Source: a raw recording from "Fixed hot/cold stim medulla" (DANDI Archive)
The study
Two-photon calcium imaging in live larval zebrafish while the water flowing past them is warmed and cooled, to ask how medulla neurons represent hot and cold.

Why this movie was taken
It is one of many recordings; optical planes through the hindbrain were imaged one after another, each during its own run of the same temperature sequence. This is plane index 8 of fish 90 (5 days post fertilisation, nac -/-; Elavl3-H2B:GCaMP6s), aimed at the medulla; neighbouring regions may be included. H2B:GCaMP6s sits in neuronal nuclei: each small spot is a nucleus, brighter when its neuron is active. One grey panel, 0-1068 s, 171 frames, each a 6.3 s average of 15 raw frames, so faster changes are blurred. Pixels 0.893 µm; 1.3 px smoothing; fixed contrast, gamma 0.75; no motion or bleaching correction. Focal drift is possible, fine speckle is photon noise, and orientation may be rotated or mirrored. Approximate temperatures (°C): 24.8 at 0 s; 18.6 at 77 s; 25.3 at 102 s; 24.0 at 134 s; about 31 at 160-171 s; 28.7 at 194 s; about 34 at 215-225 s; 31.9 at 321 s; about 18 at 413-497 s; 25 at 541-625 s; 32.5 at 661-733 s; 25.8 at 805 s; 24.6 at 866 s; 18 at 921-970 s; 29 at 1005-1021 s; 25.3 at 1051 s; 30.2 at 1068 s.

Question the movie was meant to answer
Does nuclear fluorescence change with water temperature in this plane, and if so, in which spots, where and when?

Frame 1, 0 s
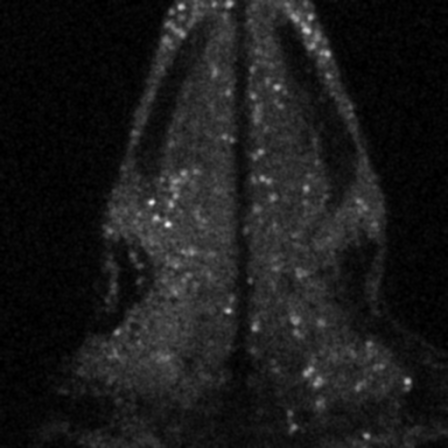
This is the hindbrain of a living 5-day-old zebrafish, cut optically so that both halves flank a dark, nucleus-free midline. The brain narrows toward one end, probably the caudal medulla approaching the spinal cord. The long dark bands inside the lateral margins are probably neuropil, where axons and dendrites meet and a nuclear indicator gives little signal.

From other work in larval zebrafish, trigeminal neurons sense skin temperature and send axons into the hindbrain, where medullary neurons turn that input into signals for heating, cooling or absolute temperature, which help select swimming. When a neuron fires, calcium enters the cell and reaches its nucleus, where H2B:GCaMP6s brightens, then fades over seconds. The coming cooling and warming steps will test which cells follow temperature, its rate of change, or neither.

At about 24.8 °C, most neurons are dim and merge into an even background. A minority have bright nuclei: a lateral cluster on one side, scattered cells beside the midline, groups in the broad end and rows along the margins at the narrow end. These cells may be spontaneously or tonically active, or simply express more indicator; one frame cannot separate these, nor does the side-to-side difference yet indicate lateralised coding, since a tilted plane would also produce it.

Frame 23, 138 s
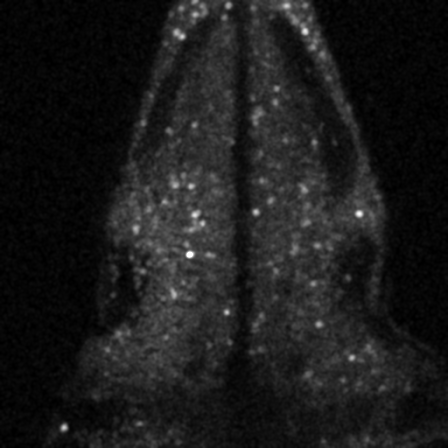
As the water cools toward about 18.6 °C, activity rises across much of this plane and most strongly in a compact group of neurons in one half of the hindbrain, medial to the lateral dark pocket. Its nuclei begin to brighten by 57 s, peak at 69-82 s and are back near background by 101 s, once the water is near 25 °C. One of them is bright only from about 57 to 88 s. These are candidate cold-responsive neurons, probably driven by trigeminal input, though one trial cannot separate low temperature from falling temperature or a movement-related burst. Nuclei along both outer margins and medial to the neuropil bands also brighten at 69-88 s; the tissue slides by about 2.5 µm and back with the temperature, so part of this wider rise may be focal.

One nucleus nearer the midline behaves differently. It is bright from 25 s through cooling, dim at 107-113 s and bright again from 119 s. A nucleus near the opposite pocket also dims at 107-113 s and returns. Fast warming may have suppressed both, but a brief focal shift or spontaneous activity also fits.

The bright lateral cluster at 0 s gives way to a different set of nuclei by 25 s, probably a focal shift, so that frame is a poor baseline.

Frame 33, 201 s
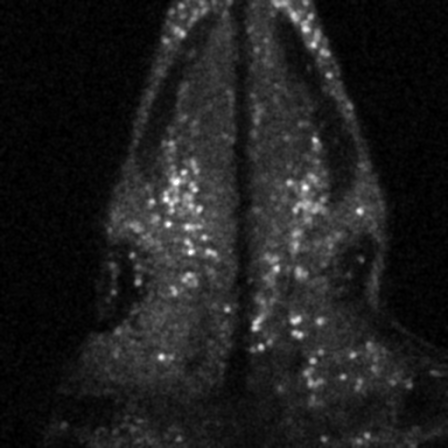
Warming now recruits neurons in both halves of the hindbrain, a much broader response than the one to cooling. Two roughly mirror-image clusters, medial to the ends of the long neuropil bands, begin to brighten by 157 s, as the water climbs from about 24 toward 31 °C. By 170 s they are strongly active, and more nuclei have joined in a column running toward the broad end. Paired clusters argue against a one-sided artefact and probably reflect trigeminal heat input reaching both sides.

The clusters stay bright to 201 s although the water has slipped to about 29 °C. This outlasts nuclear GCaMP6s decay, so they probably follow sustained warmth or integrate it rather than signal only rising temperature. One nucleus instead flares at 170 s and is much dimmer by 182 s.

Groups in the broad end and beside the midline join later, from about 182 s, mostly in one half. A midline-adjacent nucleus in that same half fades during warming, perhaps through inhibition; focal drift could contribute.

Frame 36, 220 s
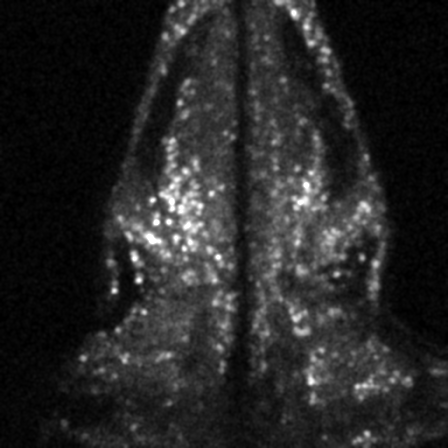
The second, hotter warming step, from about 29 toward 34 °C, enlarges the heat response instead of merely repeating it. The paired clusters were still active when it began. By 214-220 s, more nuclei are bright among them and up the medial edge of the neuropil, more densely in one half. In both halves, activity also reaches a band running outward to the lateral pockets. This fits graded recruitment, with stronger trigeminal heat input bringing higher-threshold neurons past firing threshold, though neurons integrating accumulated warmth would look similar.

Neurons flanking the midline in the broad end also change: those in the previously quiet half brighten from 207 s, while the strongest nuclei opposite fade by 214 s. Inhibition or adaptation could explain the fading, but tissue outlines and background nuclei shift at the same time, so a focal change probably contributes. The cluster cores keep recognisable nuclei throughout, making their sustained activity the firmer result; some apparently recruited cells may simply have moved into the plane.

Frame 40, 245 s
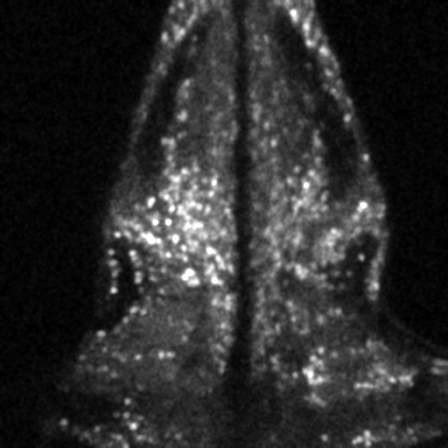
The heat response keeps developing although the water has reached its peak near 34 °C and probably begun to cool slightly. In the more active half, cells between the cluster and the midline brighten by 226 s. A compact group and a neighbouring oblique row at the cluster's broad-end edge grow from faint at 220 s to among the brightest nuclei by 245 s. Slow growth at near-steady heat suggests neurons that accumulate input, perhaps through recurrent excitation, or high-threshold cells with a delay; a slow nuclear calcium rise would add some lag.

The opposite cluster's core is as bright at 239 s as at 220 s and weakens only at 245 s, where its nuclei are blurrier, so focus is likelier than adaptation. A group near the midline in that half's broad end has dimmed by 239 s, consistent with adaptation or inhibition, though focus could contribute there too.

The tissue shifts at 226-232 s, but at 239 s it lies much as it did at 220 s, and the compact group is still brighter. Its activation is therefore convincing; isolated newcomers and the blurrier rows at 245 s are less so.

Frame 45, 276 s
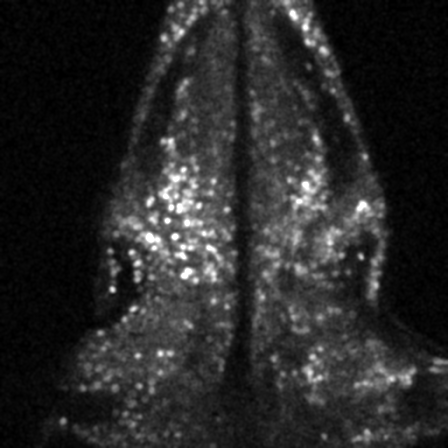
The heat response is now being held rather than built: as the water probably eases from about 33.5 to 33 °C, many neurons in the more active cluster stay bright, including recognisable single nuclei. The signal has persisted for about a minute after the peak, far longer than indicator decay, so these cells must still be firing. This supports coding of absolute warmth or a slowly leaking integrator over a pure heating-rate signal.

The compact group and oblique row stop growing and weaken modestly by 270-276 s, as do cells flanking the midline just beyond them. Declining heat drive or adaptation could explain this.

The opposite cluster's core also holds: after one weak frame at 245 s it is distinct again by 258 s and bright at 276 s, so it shows no lasting adaptation here.

Scattered nuclei also emerge in the broad end on the more active side from 258-264 s. Background tissue changes with them, so a slight focal shift may reveal them rather than heat recruiting them.

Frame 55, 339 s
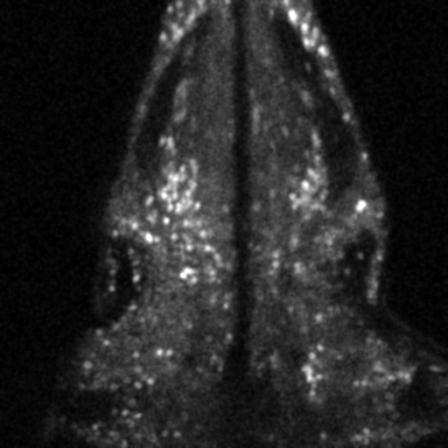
The heat response holds through this interval, with fluctuations, and some cells drop out at 339 s, by when the water has begun its descent from about 32 °C to near 29 °C. Both cluster cores dim together to about half by 302 s and are fully bright again one frame later, at 308 s. Two sides changing in step and recovering so abruptly point to a focal shift rather than neurons pausing. The compact group barely changes meanwhile and keeps firing about 100 s after the peak, which further supports sustained warmth coding, or a very slow integrator, over heating-rate signals.

One neuron between the first cluster and the compact group follows its own course: its nucleus is among the brightest at 289-295 s, dims from 308 s and is faint at 339 s, while a close neighbour stays visible. It may have a higher temperature threshold, or be adapting.

By 339 s, many cells between that cluster and the midline are dimmer, to roughly half, but the paired cluster cores and compact group remain active. Falling heat drive could silence weakly driven cells first. However, nuclei also fade or smear beside the lateral pockets and across the background, so a focal shift or movement probably explains much of this sudden loss.

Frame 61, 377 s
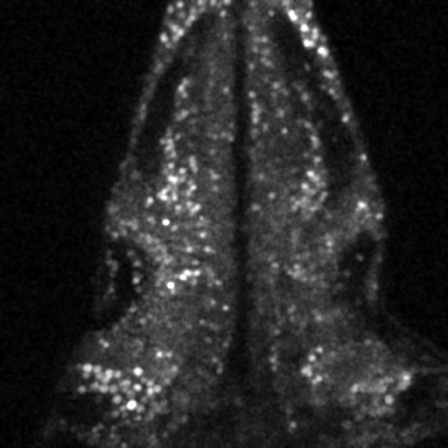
As the water cools quickly, from about 29 to 24 °C, the hindbrain's activity begins to shift from the heat-driven clusters toward a different population. In the broad end of the more active half, a lateral group of large, round nuclei brightens from about 352-358 s and is prominent by 377 s, while a nearby pair of nuclei changes little. Many were already faintly visible in the same places, so these neurons are probably excited by cooling or released from heat-driven inhibition. The opposite broad end shows a weaker counterpart.

The paired heat clusters are still near full strength at 371 s, at about 24.6 °C, apart from a one-frame dip at 364 s, and first weaken at 377 s. Firing this far into cooling, below the temperature at which they came on, fits delayed shut-off or slow integration better than a strict temperature readout. The compact group stays active, and a nucleus at its lateral edge becomes bright at 371 s.

Other heat-driven cells go sooner. Some lost at 339 s return at 346 s, but those between the cluster and the midline stay at about half, and the oblique row beside the lateral pocket falls by two-thirds at 352 s. Nuclei emerging beside the narrow end's midline suggest that focus is drifting again, perhaps exaggerating both this loss and the new group's rise.

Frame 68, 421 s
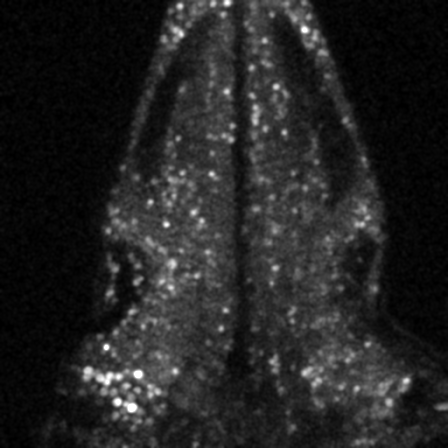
The heat-driven network is shutting down as the water falls from about 24 to 18 °C. The cores in the less active half reach background by 390 s; those in the more active half drop by half at 383 s, hover there until 408 s and fall again by 415 s. The compact group stays at full strength to 396 s and then fades to about a fifth by 421 s, so it outlasts the cores. Loss of warm trigeminal drive, perhaps with cold-driven inhibition, would end firing held for nearly three minutes; slow integrators may simply have run down. However, the steady pair of nuclei in the broad end fades over the same 396-415 s, so a focal shift may account for part of the compact group's loss.

The large nuclei in the broad end brighten by about a third more, level off at 396-408 s and begin to weaken as cooling ends. A nucleus just beside them brightens by 402 s and persists. Medial to the lateral pocket, neurons of the cold-responsive region seen near 69 s are coming back: one appears at 402 s, at about 20 °C, and stays on, and the group reaches about half its first strength by 421 s.

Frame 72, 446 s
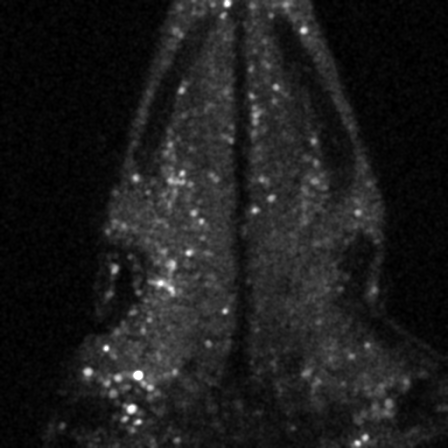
With the water held near 18 °C, the neurons that responded to cold near 69 s are switching back on medial to the lateral pocket in the more active half, while the paired heat clusters stay weak. The group climbs steadily and at 446 s has about 70% of its first strength. Many of the same nuclei take part: one, lit since about 402 s, stays on, and two or three adjoining nuclei more laterally sharpen and brighten at 446 s. Activity that grows after the temperature has stopped falling is not a pure cooling-rate signal and suggests that some of these cells follow low temperature itself. Focus returning to this depth could still contribute to the slow climb. Recruitment remains local, so sustained cold does not drive most neurons in this plane.

The large-nucleus group in the broad end thins progressively, although its brightest cells and the nucleus beside them hold steady. Decay of a cooling-evoked response could contribute, but nuclei also vanish across both halves and along the margins, while new ones emerge near the midline, so focal drift is probably involved. Tonic cold firing remains plausible only for the persistent cells.

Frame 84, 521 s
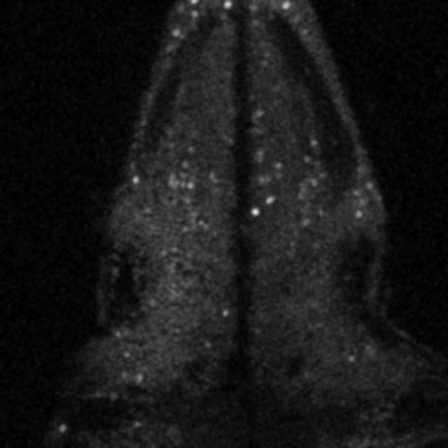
The cold-responsive group medial to the lateral pocket stays active through most of the 18 °C plateau, then goes quiet as the water rewarms to about 22 °C by 521 s. It is strongest at 452-478 s, about 85% of its first response, although the water has been steady and cold for about a minute. One nucleus that also lit at 57-88 s stays bright until about 503 s, so it behaves like a tonic cold neuron, switched off by warming. Its neighbours take turns: the curved row fades by 484 s, two adjoining nuclei are brightest at about 471-484 s, and another nucleus is bright at 496 s. The population thus partly adapts while individual cells hold.

Two neurons beside the opposite midline also follow the cold. They more than double in brightness between about 430 and 470-496 s, then weaken on rewarming but remain visible at 521 s. Release from warm-driven inhibition, or cold excitation, could explain this.

Nuclei in the adjacent pocket fade at 521 s, and the large broad-end nuclei disappear during steady cold as tissue margins change, so focal drift contributes. The paired heat clusters have not revived.

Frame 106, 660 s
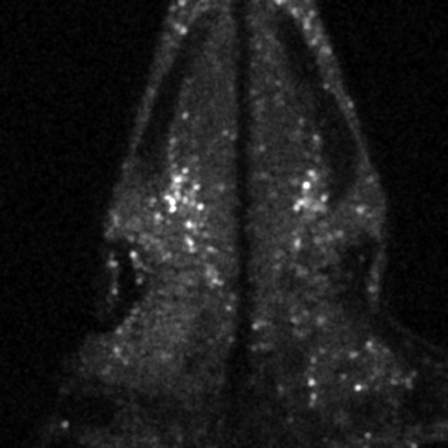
The paired heat clusters have revived with the second warming, reproducing the first response. While the water was held near 25 °C, the more active half's cluster showed only a few bright nuclei. By 635 s, as the water probably passed 27 °C, the opposite cluster began to brighten, and at 660 s, near 32.5 °C, both are densely active. Recruitment on both sides after complete cold silencing makes a repeatable trigeminal heat drive convincing. Return to 25 °C alone did not trigger it, which favours a warmth threshold or renewed heating over mere release from cold.

The two opposite midline neurons fade during the 25 °C hold and are nearly lost at 660 s. They are much fainter at 635 s than at 547 s, although nearby nuclei match, so warm suppression is possible.

A tight group near the opposite broad-end midline, the one that was bright at 182-220 s, lights briefly at 597 s, during steady 25 °C, and again at 653 s during heating, so it is not tied strictly to heat. Focus shifts at 565-616 s and again by 660 s, so cluster size is uncertain. The opposite broad end's nuclei emerge before heating, so drift or spontaneous activity probably explains some of them.

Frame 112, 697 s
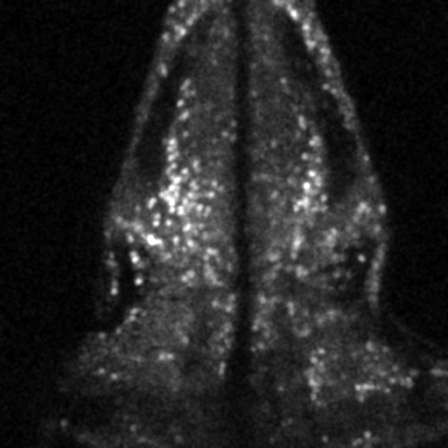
The heat network keeps building although the water is now held near 32.5 °C, so recruitment continues after warming has stopped. In the more active half, neurons fill in the cluster by 666 s and a column lights up along the medial edge of the neuropil. The oblique row beside the lateral pocket strengthens by 672 s and remains visible through 697 s. The opposite cluster's core stays bright with less growth, though a few cells medial to it appear from 678 s.

This repeats the spread seen during the first heating and again argues against pure heating-rate coding. Persistent warm input, probably accumulated through recurrent excitation, could recruit later cells, with nuclear calcium lag explaining some of the earliest growth.

The abrupt increase at 697 s is less secure. Nuclei along the margins, beside the midline and in the broad end brighten or smear together, suggesting movement or refocusing, and one near-midline nucleus flickers between frames. The core, column and oblique row are therefore the reliable response.

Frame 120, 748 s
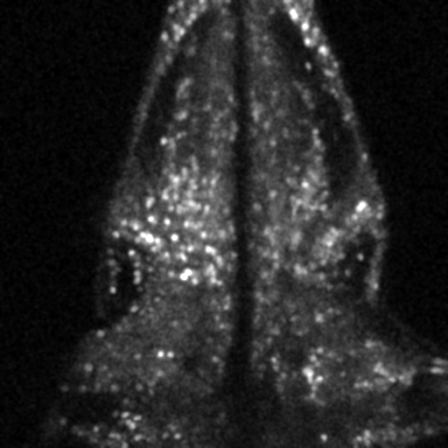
The second wave of heat recruitment now arrives: in the more active half, late-responding neurons at the cluster's broad-end edge switch on while the water is still near 32.5 °C. The compact group brightens from 704 s and is prominent by 716 s, when the cluster and column look much as before, so focus alone is unlikely to explain it. Cells between it and the midline follow by 722-729 s, and one round nucleus beside the oblique row emerges from 716 s. This repeats the first heating's order, cluster before compact group, without reaching 34 °C. Delay at constant temperature favours slow accumulation, probably through recurrent excitation, over a fixed threshold near 34 °C.

The column and opposite core fade at 722 s, largely return by 741 s and fade again at 748 s: alternating focus, not cessation. The 697 s pattern recurs too, so it was probably one focal depth rather than a movement smear. Cooling has probably just begun, to about 31 °C, with no convincing shutdown yet.

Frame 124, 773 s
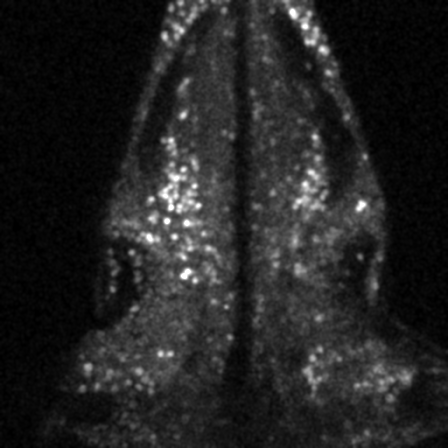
The heat network may be starting to shrink as the water cools, from about 31 to 29 °C, but not all cells dim together. In the more active half, the neurons between the compact group and the midline stay bright through 760 s, weaken by 766 s and are at about half strength at 773 s. The oblique row beside the lateral pocket also dims, as does the opposite band leading to its pocket. The compact group and both cluster cores remain bright, so total loss of focus cannot explain this. Weakly driven or higher-threshold cells may be falling silent first, while the cores hold their firing. Yet the cores themselves were dim at 748 s and full again at 754 s, so the plane is moving between depths and a partial refocusing could produce the same pattern.

Large nuclei in that half's broad end begin to emerge at 766-773 s beside the unchanged pair, as in the first cooling. Appearing in water still this warm, they fit falling-temperature sensitivity or release from heat-driven inhibition better than a cold threshold. However, nuclei nearer the broad-end edge vanish meanwhile, so drift between focal depths could reveal them.

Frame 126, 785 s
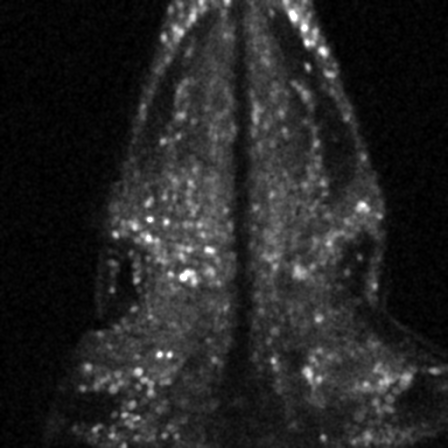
The paired heat clusters appear to collapse within about 12 s as the water cools through probably 29 to 28 °C, but most of this loss is unlikely to be neurons switching off. Both cores dim together by 779 s and nearly disappear at 785 s, while nuclei near the broad-end edge emerge and the neuropil outlines change at the narrow end. The plane has probably moved to the alternate focal depth again, although falling heat drive could add to the dimming.

Neurons visible at both depths are more informative. The compact group remains as bright as before, so late-recruited cells keep firing as the water cools, consistent with slow integration. Some large nuclei in the broad end also persist and keep brightening, making their activity during cooling somewhat more credible.

The oblique row and cells between the compact group and the midline, dim at 773-779 s, are brighter again by 785 s, so their dimming was not a lasting shut-off; focus probably contributed.

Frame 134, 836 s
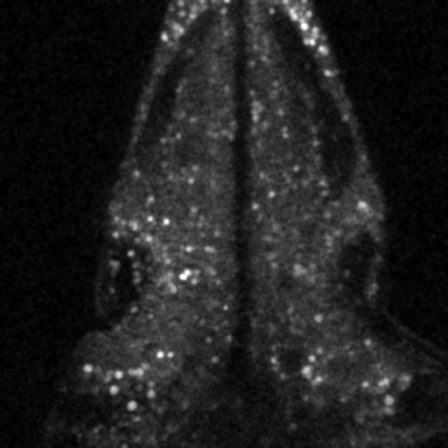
The paired heat clusters now truly switch off as the water eases to about 25 °C. Both cores are densely active again at 792 s, so the 785 s loss was a focal excursion; they are dimmer at 804 s (about 26 °C) and nearly gone by 817-829 s. Nuclei near the compact group match closely between 792 and 829 s, so silencing is more likely than another change of depth. The cores fall through half strength near 26 °C here, but near 23 °C in the faster first cooling. A warmth threshold in the mid-20s therefore works only with a shut-off lag of some tens of seconds, longer than nuclear indicator decay.

The compact group outlasts them but shrinks to two or three bright nuclei by 836 s, as the opposite band toward the lateral pocket fades. This fits the last-recruited cells running down slowly.

One neuron lateral to the cluster, already bright during the heat, is brightest at 811-817 s and then fades. The broad end's large nuclei brighten until about 820 s, 15 s after the fast cooling ends, and are down by a third at 836 s. That timing suits a response to falling temperature, but neighbouring nuclei vanish, so drift still clouds it.

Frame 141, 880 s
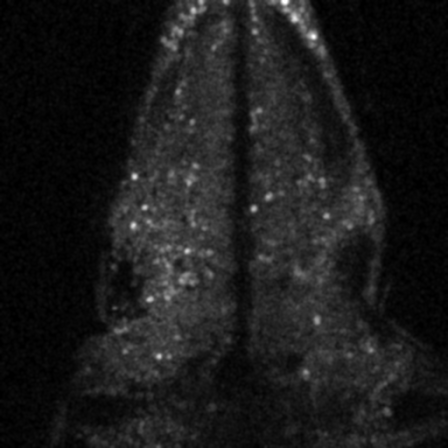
A small neuronal population medial to the lateral pocket in the more active half starts to light up as the water leaves about 24.6 °C and probably slips toward 23 °C. Several nuclei there brighten at 873 s and more stand out at 880 s, where the 69 s cold response arose. This may be an early response to falling temperature, but tissue outlines are changing, so it is provisional.

The compact group's last bright nuclei dim stepwise from 848 s and are merely grey by 873 s, consistent with slow run-down of heat-driven firing. The steady pair in the broad end stays bright to 867 s, so a change of depth alone does not easily explain that loss.

The large broad-end nuclei fade in both halves and are almost gone by 867 s, while the water is only drifting toward 24.6 °C and before the new cooling starts; the pair beside them dims only afterwards. Decay of a response to the earlier fast cooling fits, though drift may add to it.

Two neurons beside the opposite midline, probably those lost during heating, are distinct again, one of them strong from about 848 s. Release from warm suppression is possible.

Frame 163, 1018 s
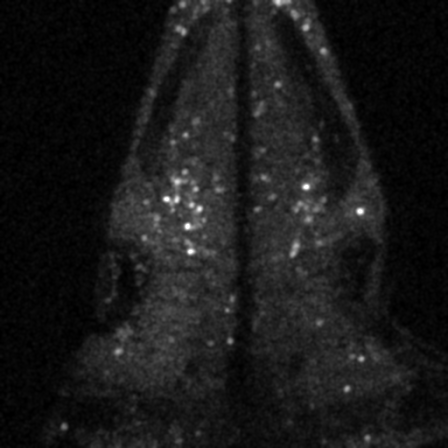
Falling temperature now excites the cold-responsive neurons unmistakably, confirming the provisional start at 880 s. Medial to the lateral pocket in the more active half, a few nuclei flare by 892-905 s. The group is brightest and largest at 917-924 s, just as the water reaches 18 °C, falls to about half by 949-955 s and is mostly faint by 974 s. Most cells therefore adapt or favour falling temperature. One does not: the nucleus that stayed on through the previous cold plateau lights at 917 s, holds its brightness through 968 s and drops out at 974 s, just as warming begins. The cold population thus mixes transient with tonic cells. The location and several nuclei match 69 s, so this is a third response by the same group.

Rewarming brings the heat network back for a third time. A few neurons in the more active half's cluster stand out by 1005 s, near 28.6 °C, and both clusters are active at 1018 s, near 29 °C. The pair beside the opposite midline, bright in the cold, fades again from 993 s, supporting warm suppression, though tissue outlines also change. A neuron near the opposite pocket is bright from about 936 s, drops out at 999-1005 s during fast warming and is bright again by 1012 s, so it tracks neither hot nor cold simply.

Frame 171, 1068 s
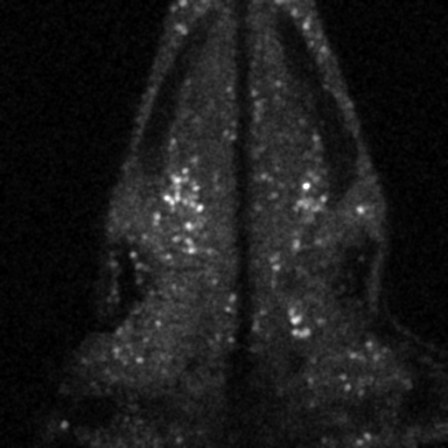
The paired heat clusters follow a brief dip in temperature and recover. Both are active at 1024 s, near 29 °C, weaken by 1049 s as the water reaches about 25 °C, and are bright again by 1068 s, near 30 °C. Focus shifts at 1030 and 1049 s, but recognisable core nuclei at 1062 s are still dimmer than at 1024 or 1068 s, so the dip is probably real. Tracking this quick favours ongoing trigeminal warm input over slow integration in the cores.

Medial to the lateral pocket, in the cold-responsive region, one or two nuclei flare at 1049-1062 s and are gone by 1068 s. The brightest of them also flared during warming at 647 s and near 375 s, so this looks more like irregular activity than a cooling response starting well above 18 °C.

A tight group near the opposite broad-end midline, faint at 1062 s, becomes strongly active at 1068 s. The same group was bright at 182-220 s during the first heating and briefly at 597 and 653 s. It did not visibly respond at 1018-1024 s in similar heat, so it probably fires in bursts that fast warming can promote, perhaps linked to movement; a focal shift remains possible.

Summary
In other larval zebrafish work, trigeminal neurons carry skin temperature into the hindbrain; firing there raises nuclear calcium and brightens H2B:GCaMP6s. Here warming drove one neuron cluster on each side of the medulla, medial to the caudal neuropil. Both came on at 157-170 s, stayed bright through the warm period until 371 s, and shut down between 377 and 415 s as the water fell from about 24 to 18 °C. They returned at 635-660 s, fell silent by 817-829 s near 25.5 °C, and fired again at 1018-1024 s and 1068 s. A compact group beside one cluster joined later (226-245 s; 704-716 s) and outlasted the cores, as if it accumulates heat input, probably through recurrent excitation. A smaller population medial to one lateral pocket responded in all three cold periods: 57-88 s, about 402-503 s and 892-968 s. Most of its cells weakened while the water was still cold, but one stayed on until each warming. Quick recovery of the cores favours ongoing warm drive; slow integration better suits the late group. The tissue slid about 6 µm within the plane, following water temperature with a lag, and focus moved between depths, so focal change is partly locked to the stimulus.

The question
Answered yes for heat and for cold, with depth as the main caveat. The paired clusters brightened during every major warming. At closely matched tissue structure, their nuclei are sparse at 138 s (about 24 °C) and dense at 182 s (about 30 °C), and active again at 1018 and 1068 s, so focus does not explain the core response. Cells toward the midline and the lateral bands join mainly above 31 °C, suggesting graded drive, but they appear while the tissue is shifting. The cold-responsive nuclei recur at the same places in each cooling. In the second, they peak at 452-478 s, about a minute after the water reached 18 °C, at about 85% of their first strength, which rules out a pure cooling-rate code. In one plane of another fish, bilateral groups medial to the pockets also brighten in all three cold periods and partly fade during the plateaus. Large broad-end nuclei brighten after heat as the water cools and fade soon after cooling ends; they are not seen in the first or third cooling here, so drift is not excluded. Exact thresholds need motion-corrected volumetric traces.

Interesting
1. The compact group joins about a minute after the cores and falls silent after them. It may be an integrator storing recent heat. Confidence is moderate: the order occurred twice, and in the second cooling a neighbouring steady pair stayed in view while the group faded, though in the first they faded together. Holding temperature steps of different lengths, then ablating the cores, would test whether the group accumulates their output.

2. Two neurons beside the opposite midline are bright in all three cold periods (about 81 s, 458-503 s, 936-986 s), and fade as each warming begins (144-182 s, 622-660 s, 993-1005 s). Heat may inhibit them, giving opponent coding. Confidence is moderate, because of three repeats, but drift follows temperature too. Volumetric imaging with a stable reference label, plus blocking glycine and GABA receptors, would test this.

3. A tight group near the opposite broad-end midline is strongly active at 182-220 s and 1068 s, with brief flashes at 597 s (steady 25 °C) and 653 s, yet similar heat at 1018-1024 s did not visibly recruit it. It could be a swim-related burst that warming makes likelier. Confidence is low. Tail recording during repeated fast warming would separate movement from sensation.

